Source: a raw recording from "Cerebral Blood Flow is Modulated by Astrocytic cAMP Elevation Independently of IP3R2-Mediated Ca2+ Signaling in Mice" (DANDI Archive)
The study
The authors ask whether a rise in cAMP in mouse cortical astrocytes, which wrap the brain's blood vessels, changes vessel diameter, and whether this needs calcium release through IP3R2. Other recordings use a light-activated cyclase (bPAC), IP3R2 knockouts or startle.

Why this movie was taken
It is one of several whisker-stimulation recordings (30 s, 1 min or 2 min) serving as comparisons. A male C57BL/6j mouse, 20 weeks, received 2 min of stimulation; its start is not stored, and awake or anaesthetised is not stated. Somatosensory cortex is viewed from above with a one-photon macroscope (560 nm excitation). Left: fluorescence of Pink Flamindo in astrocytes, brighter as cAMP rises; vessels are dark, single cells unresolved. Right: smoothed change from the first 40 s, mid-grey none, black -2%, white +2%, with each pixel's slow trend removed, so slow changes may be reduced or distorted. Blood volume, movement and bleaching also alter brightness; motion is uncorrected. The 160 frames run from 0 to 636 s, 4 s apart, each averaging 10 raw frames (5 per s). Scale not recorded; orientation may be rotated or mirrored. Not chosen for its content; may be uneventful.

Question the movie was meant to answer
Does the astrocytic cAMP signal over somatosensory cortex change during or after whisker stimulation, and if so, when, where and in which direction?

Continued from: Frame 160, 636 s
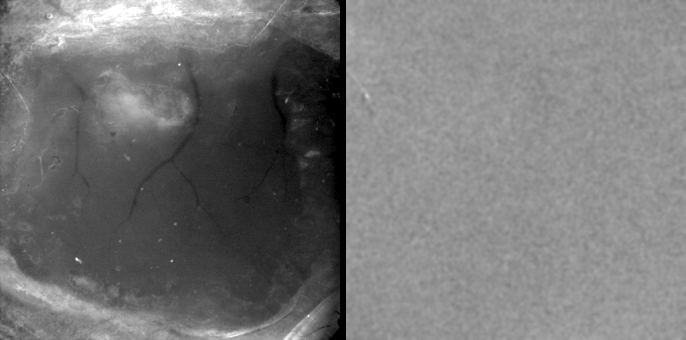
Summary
Cortical astrocytes wrap vessels with their endfeet. In other work, neuromodulators and neuronal activity raise their cAMP, and phosphodiesterases clear it. Pink Flamindo reports the pooled level, but haemoglobin in the overlying and embedded vessels also shapes the light.

One local response separates from the background. From 72 to 96 s the surface vessels brighten by 0.1-0.2% against their flanks. From about 76 to 196 s a bounded patch of cortex beyond the central vessel's fork sits about 0.09% below its surroundings. As it recovers, the vessels darken (strongest at 196 s, again at 204 s) and then settle. This most resembles hyperaemia, with extra blood dimming the tissue and oxygenation changing in draining vessels. No calibre change is resolved, so this is inferred. The much larger swings of the whole field (up about 0.6% at 116 s, down almost 0.7% at 204 s) include the non-cortical rims and are probably illumination. The marginal streak reversed sign repeatedly and is probably a shifting surface.

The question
The recorded signal does change: it falls locally, probably during the stimulus, and recovers within seconds of its probable end. The stimulus time is not stored, but the other whisker recordings compared also change from about 64-76 s. Where the dimming is clear, it lasts about 65-70 s with 1 min of stimulation and 120-130 s with 2 min, so input here probably ran from about 60 to 180 s. In a third 2-min mouse the dimming was not clear. Whether astrocytic cAMP changed is not settled. Fast onset and offset and the accompanying vessel signals favour haemoglobin; in other work, astrocytic cAMP rises slowly with prolonged noradrenergic drive (PMC6981284). A real cAMP fall or a pH effect on the sensor (PMC5544736) could contribute. No local cAMP rise stood clear during or after the stimulus; blood could mask a small one, and illumination or detrending could hide a slow, cortex-wide one.

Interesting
First, tissue and surface vessels follow different courses: the vessels brighten for about half a minute and later darken, while the tissue stays dim for two minutes. Venous oxygenation overshooting, settling and then undershooting while tissue blood volume stays raised could explain this. I am confident of the time courses, less of the cause. Two-wavelength reflectance with vessel-type labelling would test it.

Second, the dimming could hide a cAMP change of either sign. I think blood explains most of it, with moderate confidence. A cAMP-insensitive mutant sensor, or haemoglobin correction at the excitation and emission wavelengths, would separate them; a forskolin challenge would check that the astrocytes report cAMP.

Third, the bright patch beside the central vessel gained slightly more than the rest from about 112 to 200 s. Most of this scales with the field's illumination steps, so a cAMP rise there is only a weak possibility. The patch could be dense expression near an injection site, or reactive tissue. Histology for the sensor and GFAP, and a stable lamp reference, would help.

